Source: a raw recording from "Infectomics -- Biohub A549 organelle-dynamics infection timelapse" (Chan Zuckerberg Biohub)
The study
The archive collects live 3D timelapses of A549 human lung adenocarcinoma cells carrying fluorescent reporters, uninfected or exposed to Zika or dengue virus, on a combined label-free and light-sheet microscope. With this marker there are 45 Zika fields (five wells) and 9 uninfected fields (one well).

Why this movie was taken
It is one field of the Zika set (MOI 5), not chosen for what it shows; it may be uneventful. Left panel: fluorescence, green = SEC61B (endoplasmic reticulum), magenta = pAL17 (viral infection reporter). From general knowledge, not the record, such flavivirus sensors are anchored in the endoplasmic reticulum and move into the nucleus once cut by the viral protease. Right panel: label-free phase of the same field, one plane. 57 frames, 30 min apart, from 5 h to 33 h after infection (taking the archive's hours post perturbation as the first frame); 0.260 µm per pixel. Frame 9 is empty in the archive and shown black. Fluorescence is a projection that may not span the cells' whole depth, shown with gamma 0.7 and fixed contrast; the brightest parts can saturate. Bleaching, drift and focus are uncorrected. Fields of one well can overlap.

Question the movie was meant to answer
Do the endoplasmic reticulum marker, the infection reporter and cell shape change over time after Zika virus is added, and if so when and in which cells?

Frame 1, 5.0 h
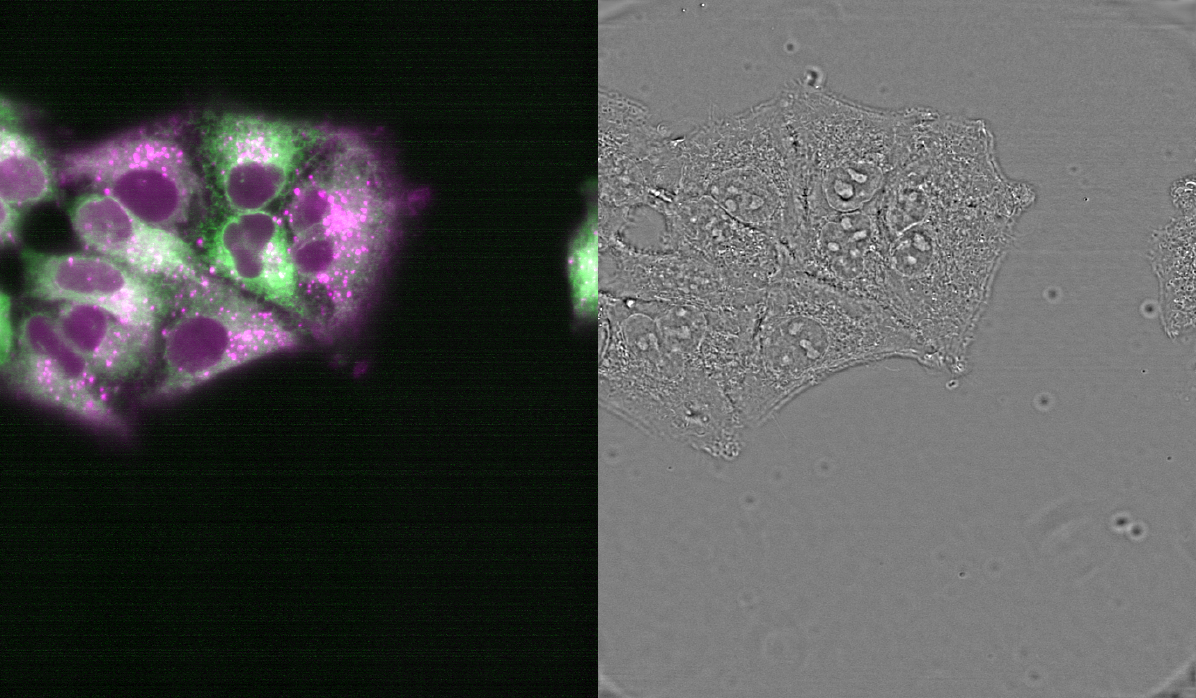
These A549 lung epithelial cells keep a continuous endoplasmic reticulum (ER), running from the nuclear envelope into the peripheral cytoplasm, where the Sec61 channel threads new proteins into or across the membrane. SEC61B, a channel subunit, marks that network here. Zika virus is known to depend on this organelle: its RNA is translated there into one polyprotein, which the viral NS2B-NS3 protease helps cut, and ER membrane is then remodelled into replication compartments. If pAL17 works like similar sensors, cleavage would free its fluorescent part to enter the nucleus, so nuclear brightening would report protease activity cell by cell.

At 5 h the cells look intact and show no clear sign of infection. They form a flat, cohesive island with spread free edges and distinct nucleoli in phase. SEC61B outlines the nuclei and fills the cytoplasm, at levels that differ widely between neighbours. Most pAL17 lies outside the nuclei, in diffuse cytoplasmic signal and bright juxtanuclear puncta, probably reporter in lysosomes or aggregates. Every nucleus holds some weaker signal, slightly stronger in a few cells on the inner side of the island; this may be baseline leakage or out-of-focus cytoplasm, so later change must be judged against each cell's own start. Several cells have paired or lobed nuclei, common in this cancer line.

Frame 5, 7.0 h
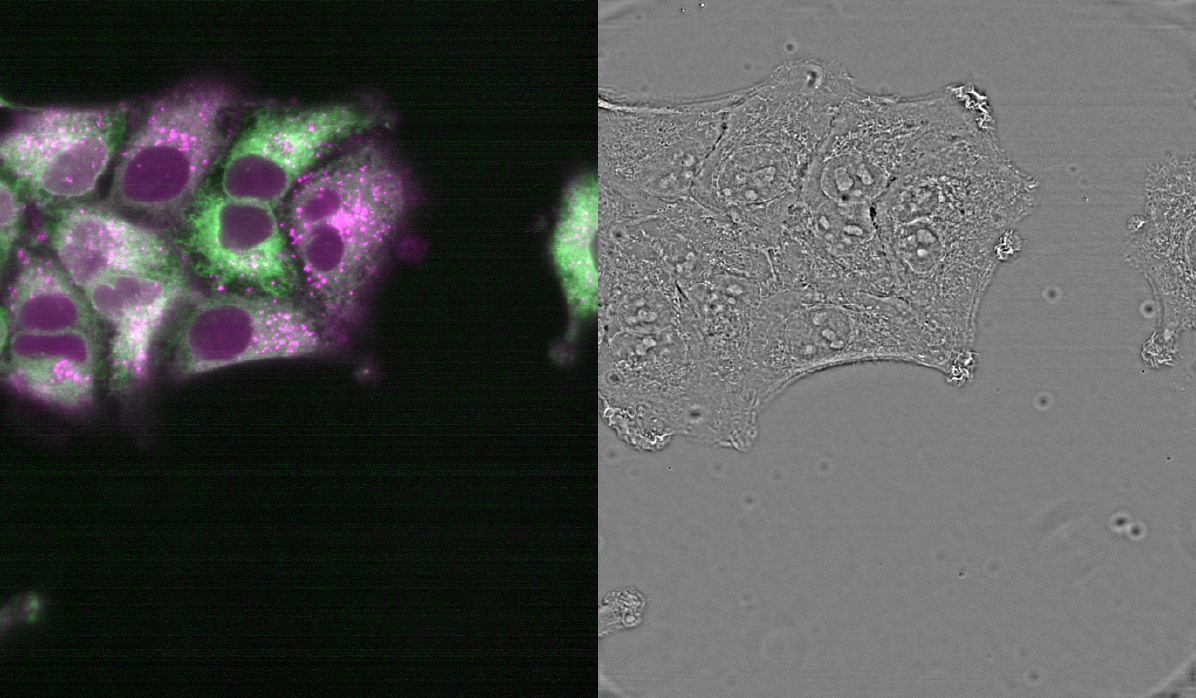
The island is behaving as a motile epithelium, and infection is not yet visible. Its cells push out ruffling lamellipodia at the corners of the free edge, where folded membrane shows strongly in phase. Ruffles come and go at the upper corners within 30 to 60 minutes, and by 7 h several are active at once. Between them the edges stay smooth and concave, probably under tension from contractile actin cables. Inside, cells slide past one another, and a small gap on the inner side narrows and closes by about 6.5 to 7 h.

Nuclei deform as neighbours shift: one lobed nucleus in the strong SEC61B pair rounds up, while a smooth inner one becomes lobed. Some of the lobing noted at 5 h is therefore changeable shape rather than a fixed feature.

SEC61B remains a reticular network with a nuclear rim, and pAL17 puncta only reshuffle. No nucleus clearly brightens above its own start, so protease activity, if any, is below what the sensor shows here.

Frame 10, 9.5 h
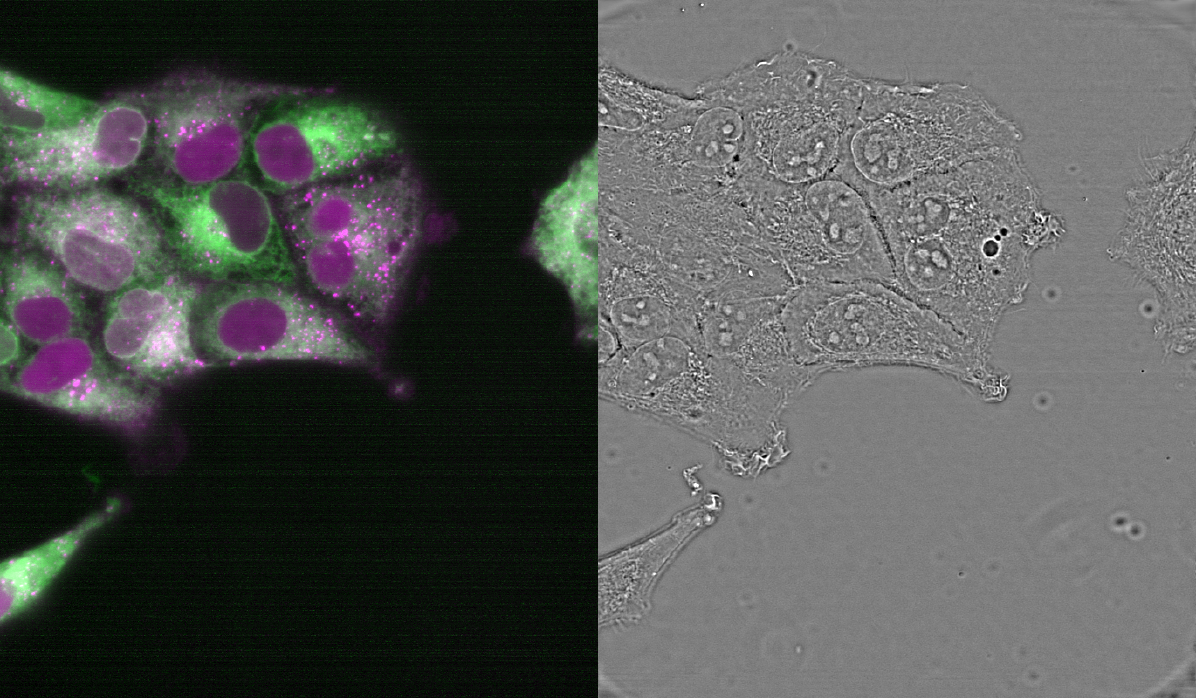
Several cells now appear to be moving reporter into their nuclei, the first hint of viral protease activity, though still a modest one. Between 7 and 9.5 h nuclear pAL17 rises by about 25 to 55% in the paired cell at the outer edge, the brighter of the lower inner pair, the upper cells and the cell along the concave edge. The lower of the two strong SEC61B cells keeps a dark nucleus, and the pale inner nuclei barely change, so the response is cell-specific. Two uninfected fields of the same experiment show no such nuclear gain. The juxtanuclear puncta dim and disperse in the outer-edge cell at the same time, but pAL17 puncta fade by a similar fraction in the uninfected fields, so this is probably bleaching or reporter turnover and says little about cleavage.

SEC61B stays reticular, with no new ER compartment evident. Migration continues: the two strong SEC61B cells move apart, the lower nucleus bending and elongating, and a spindle-shaped cell reaches toward the island's ruffling corner. Dark, probably fluid-filled vacuoles appear behind the outer ruffle from 8.5 h; they may be macropinosomes, and need not be viral.

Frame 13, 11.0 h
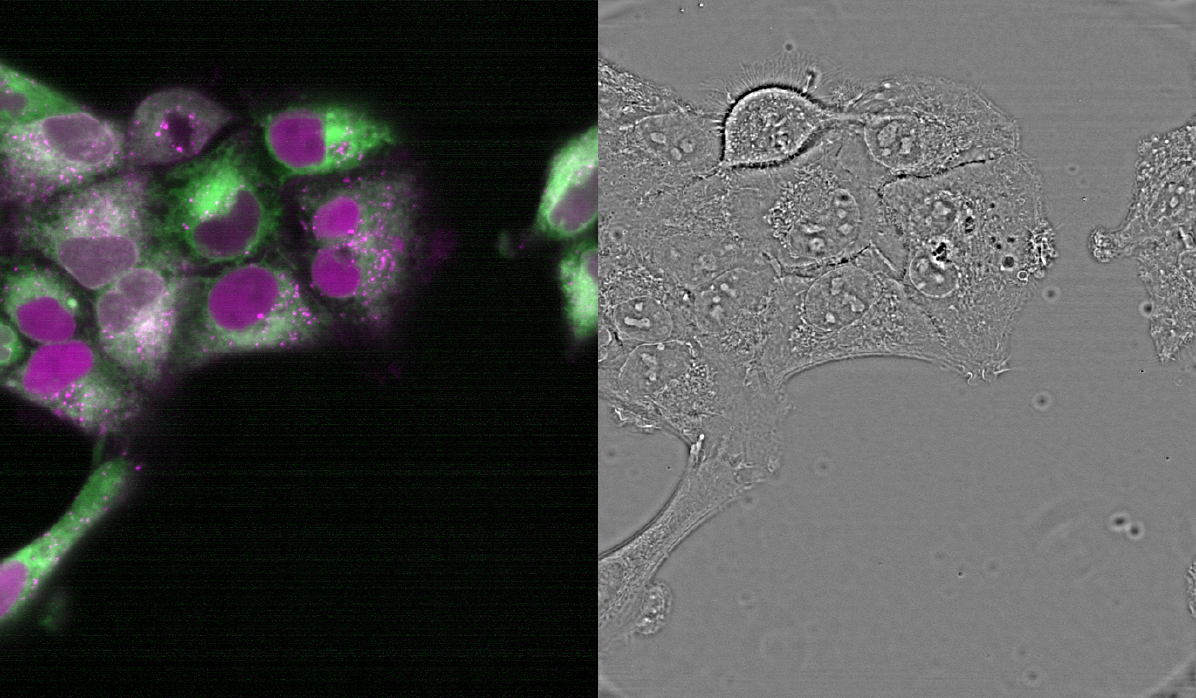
Division has begun in one of the reporter-positive cells. The upper cell beside the strong SEC61B pair was still flat with a bright nucleus at 10.5 h. By 11 h it has rounded, leaving retraction fibres on the substrate, and its pAL17 has spread through the cell around a dark centre ringed by puncta. The nuclear envelope has probably broken down, releasing the nuclear reporter while condensed chromosomes exclude it. Its lost nuclear signal is therefore not reversed infection. The isolated cell across the gap probably divided too: two small rounded bodies at 10 h respread by 11 h.

Elsewhere nuclear pAL17 keeps rising modestly, most clearly in the outer-edge pair and lower inner pair, consistent with continued protease activity. ER has gathered to one side in both strong SEC61B cells, indenting a still-dark nucleus in the lower cell and flattening a brightening one in the upper. This could be the start of viral remodelling; ordinary reorganisation remains possible, though no comparable dense mass is apparent in two uninfected fields. Vacuoles now lie against one outer-edge nucleus, apparently denting it, and the spindle cell has joined the island.

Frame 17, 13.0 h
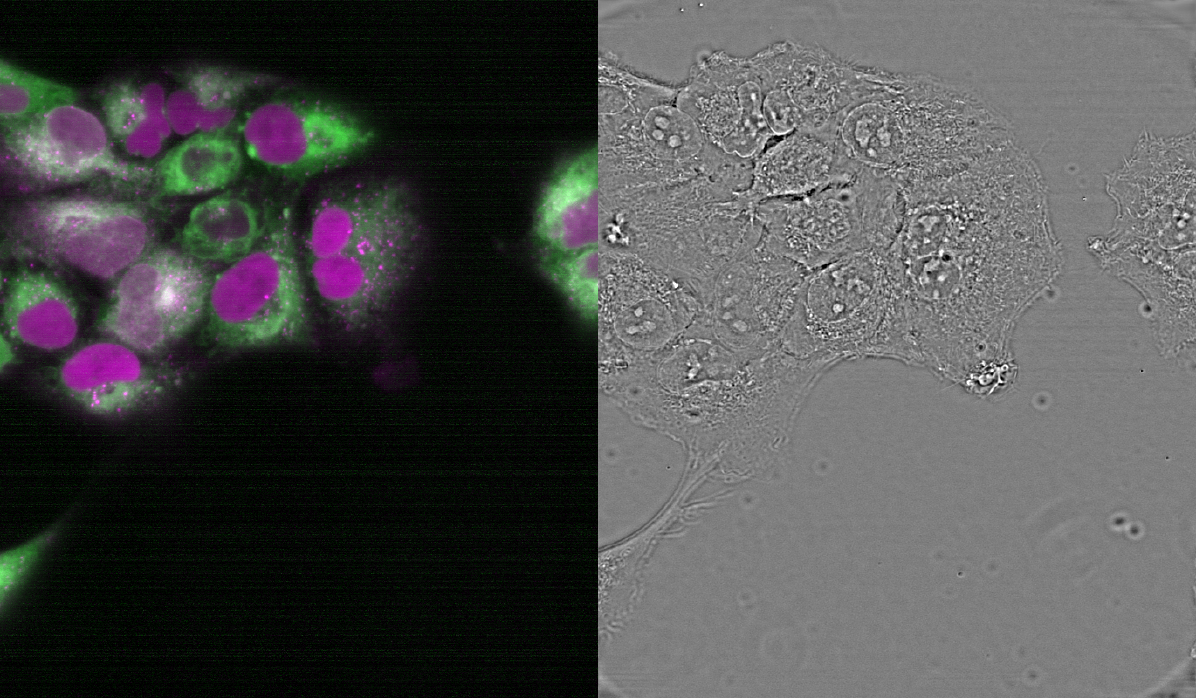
Two neighbouring cells complete division, so any infection present has not stopped their cell cycle. The upper rounded cell becomes two daughters by 11.5 h. Their nuclei are dim at first, then regain pAL17 by 12 to 12.5 h as they become lobed around rounded ER. This supports the earlier reading that mitosis released the nuclear reporter, and suggests the rebuilt nuclei import it again.

The strong SEC61B cell with the dark nucleus follows: it rounds up at 12.5 h, its ER pushed aside and folded into sheets around a dark chromosome region, and by 13 h it is two daughters with ER-rimmed nuclei. Its compact ER therefore did not prevent mitosis, which leaves open whether that ER was virally remodelled. The daughters' nuclei remain dark, but import may need more time.

The other reporter-positive nuclei brighten further, consistent with ongoing cleavage. Cytoplasmic puncta thin out, but they also fade in uninfected fields, so bleaching or turnover probably contributes. The pale inner nuclei barely change. The outer-edge vacuoles have largely gone by 12.5 to 13 h, suggesting they were transient, and the spindle cell withdraws, trailing thin strands.

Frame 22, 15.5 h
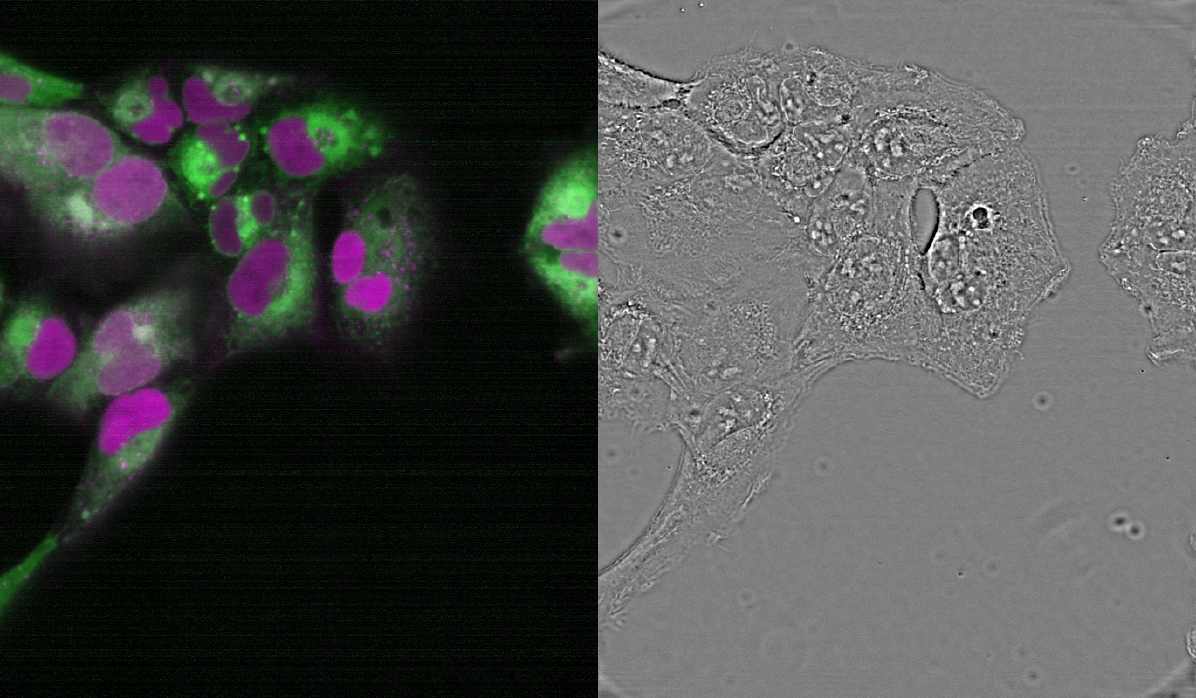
Infection signs reach a previously pale cell. In the large inner cell nearest the crowded upper group, nuclear pAL17 climbs from about 14 h to nearly half above its 11.5 h level while its cytoplasmic signal falls by more than half, and its SEC61B starts to condense beside the nucleus. The other two pale inner cells show no clear nuclear rise.

Compact ER beside bent nuclei is also spreading, resembling the perinuclear compartments into which Zika concentrates ER (PMC10754076). The lower edge cell's nucleus curves around its ER from 14 h. Both daughters of the strong SEC61B cell rebuild dense ER masses with bright droplets by 14 h; their nuclei, now unequal lobes or fragments, gain modest pAL17, suggesting protease activity or delayed import after mitosis. The upper reporter-positive cell near the free edge tightens its ER around a SEC61B-poor centre, its nucleus flattening further. That ring was present by 8.5 h, so its core may be the centrosome and Golgi region. Without viral staining, ordinary crowding remains possible elsewhere too.

Vacuoles return in the outer-edge cell; by 15.5 h a large one excludes SEC61B. A lens-shaped gap opens behind this cell from 14 h, probably because junctions yield under tension, while the lower edge cell stretches along the spindle cell's process.

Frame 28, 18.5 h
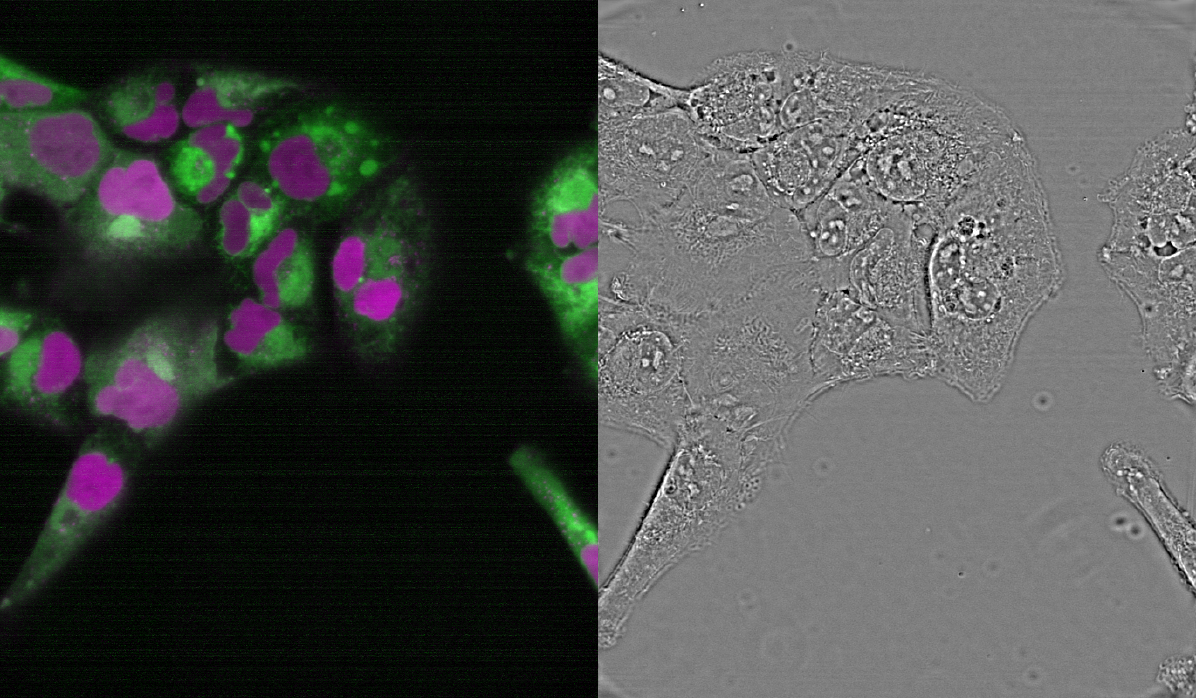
Nuclear pAL17 now climbs in both large inner cells, while another cell divides. In the one nearest the crowded upper group, the rise under way at 15.5 h levels off by about 17 h; the nucleus becomes lobed and SEC61B condenses into a compact mass against it. In the large cell at the concave edge, the whole nucleus gains about a quarter more pAL17 between 16.5 and 18.5 h, so thickening alone does not explain it, and a similar ER mass forms. Protease activity and ER remodelling therefore seem to advance together. The pale neighbour on the inner side fades instead.

The cell behind the gap enters mitosis at 16 h, losing most of its nuclear pAL17, and becomes two daughters by 17 h. Its rounding widens the gap and their respreading nearly closes it. By 18.5 h both daughters have dense ER beside bent nuclei that have regained pAL17; such rapid compaction could be viral or post-mitotic crowding.

In the upper cell near the free edge, SEC61B gathers into large globules from 17 h. These may be small replication compartments, which in other cells begin as scattered ER clusters (PMC10754076), or ER whorls or aggregated reporter; its nuclear pAL17 slowly declines. The lower edge cell narrows into a spindle but keeps its bright nucleus.

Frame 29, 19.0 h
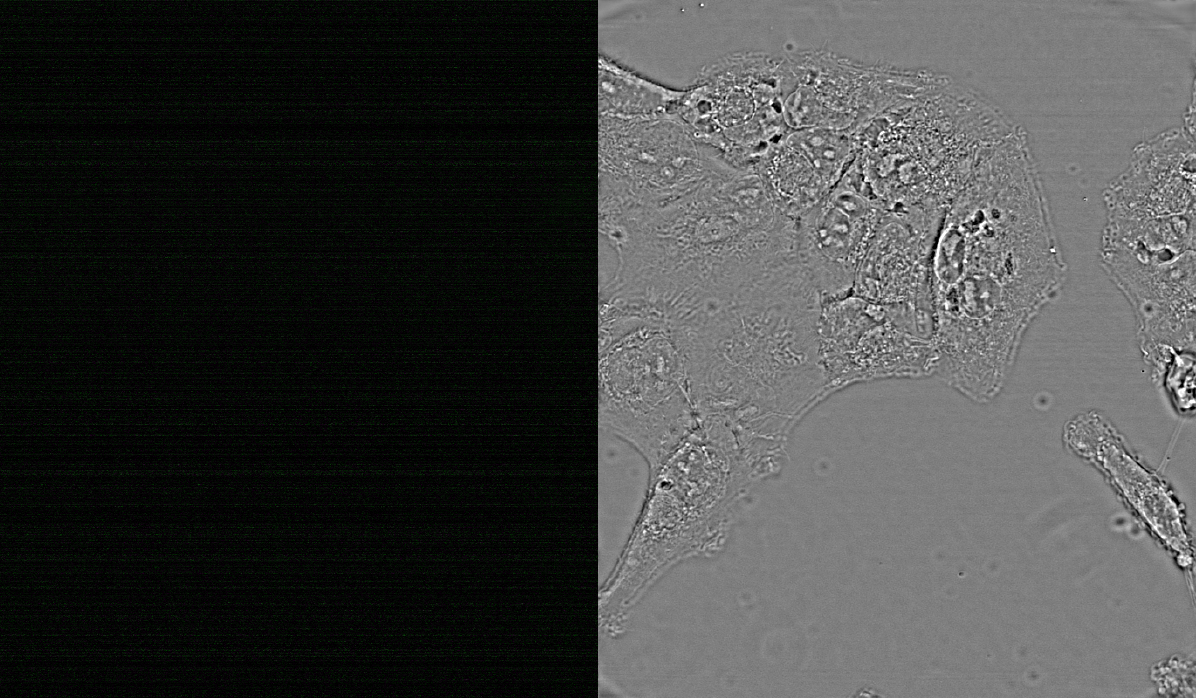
The cells keep moving and remodelling their edges, but their ER and protease reporter cannot be followed at 19 h. SEC61B and pAL17 vanish together in every cell while phase shows an intact, spread island, so this is a failed fluorescence exposure, not reporter loss or cell death. It neither supports nor weakens the infection signs noted at 18.5 h.

In phase, the outer-edge cell carries more dark vacuoles, now spread around both nuclei, and small dark vacuoles or intercellular spaces also mark the crowded upper group. Vacuoles have come and gone here before; Zika is known to cause vacuolation in some cells, but nothing here separates that from macropinocytosis.

The lower edge cell spreads again, pushing out a broad ruffled margin and losing its thick, steep side, so its narrowing was probably migratory rather than a lasting cytopathic change. Across the gap, the spindle cell advances toward the island, still tied by a fine strand to a neighbour that has become compact and highly refractile, perhaps contracting or rounding for mitosis.

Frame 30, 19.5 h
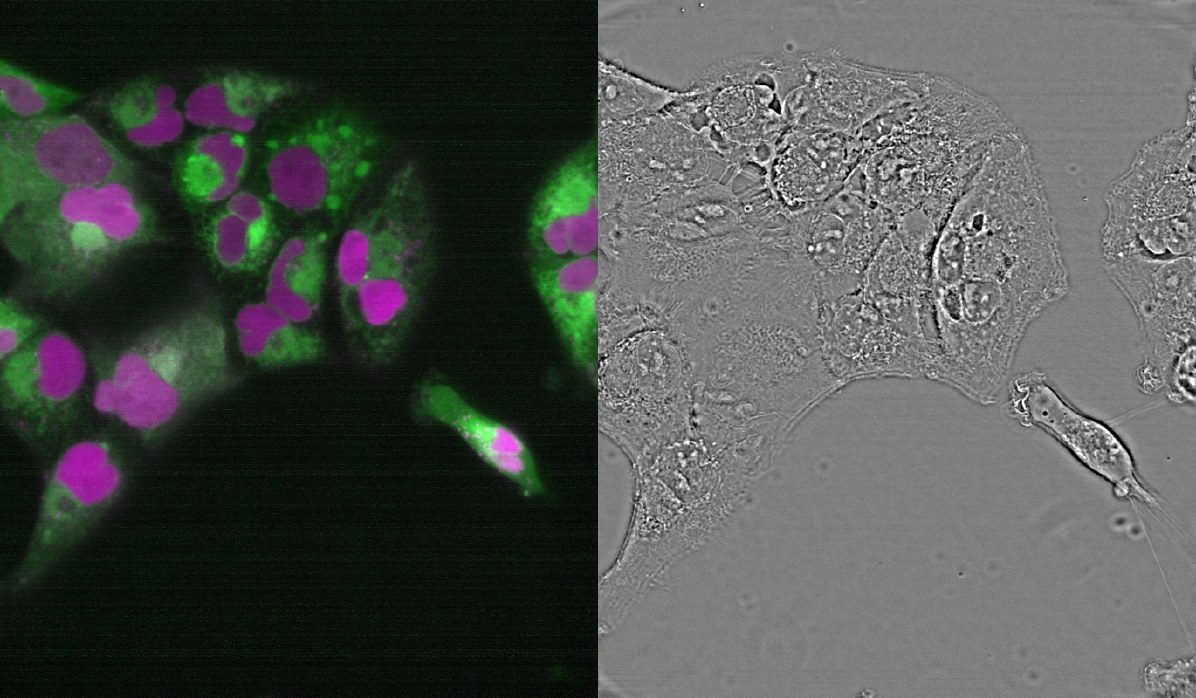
The return of SEC61B and pAL17 in every cell confirms that the 19 h loss was a failed exposure. Reporter-bright nuclei now sit beside compact ER in several cells, as expected if viral protease activity and ER remodelling proceed together. The large inner cell's lobed nucleus folds around a dense SEC61B mass, and the large cell at the concave edge shows a similar arrangement. Some pAL17 overlaps their ER, perhaps uncleaved reporter. The pairing is not strict: the globule-bearing upper cell and the pale inner neighbour keep dimmer, rounder nuclei, while the very bright outer-edge pair has only a faint rounded ER zone between its nuclei.

The spindle cell reaches the island's lower corner with a ruffling front, trailing retraction fibres. Strands now span open spaces in the crowded upper group as one strong SEC61B daughter steepens its outline, suggesting contraction against neighbours. Several outer-edge vacuoles near the upper nucleus shrink within 30 minutes, while one beside the lower nucleus enlarges and excludes both markers. Single vacuoles turn over quickly, then, without vacuolation itself going away.

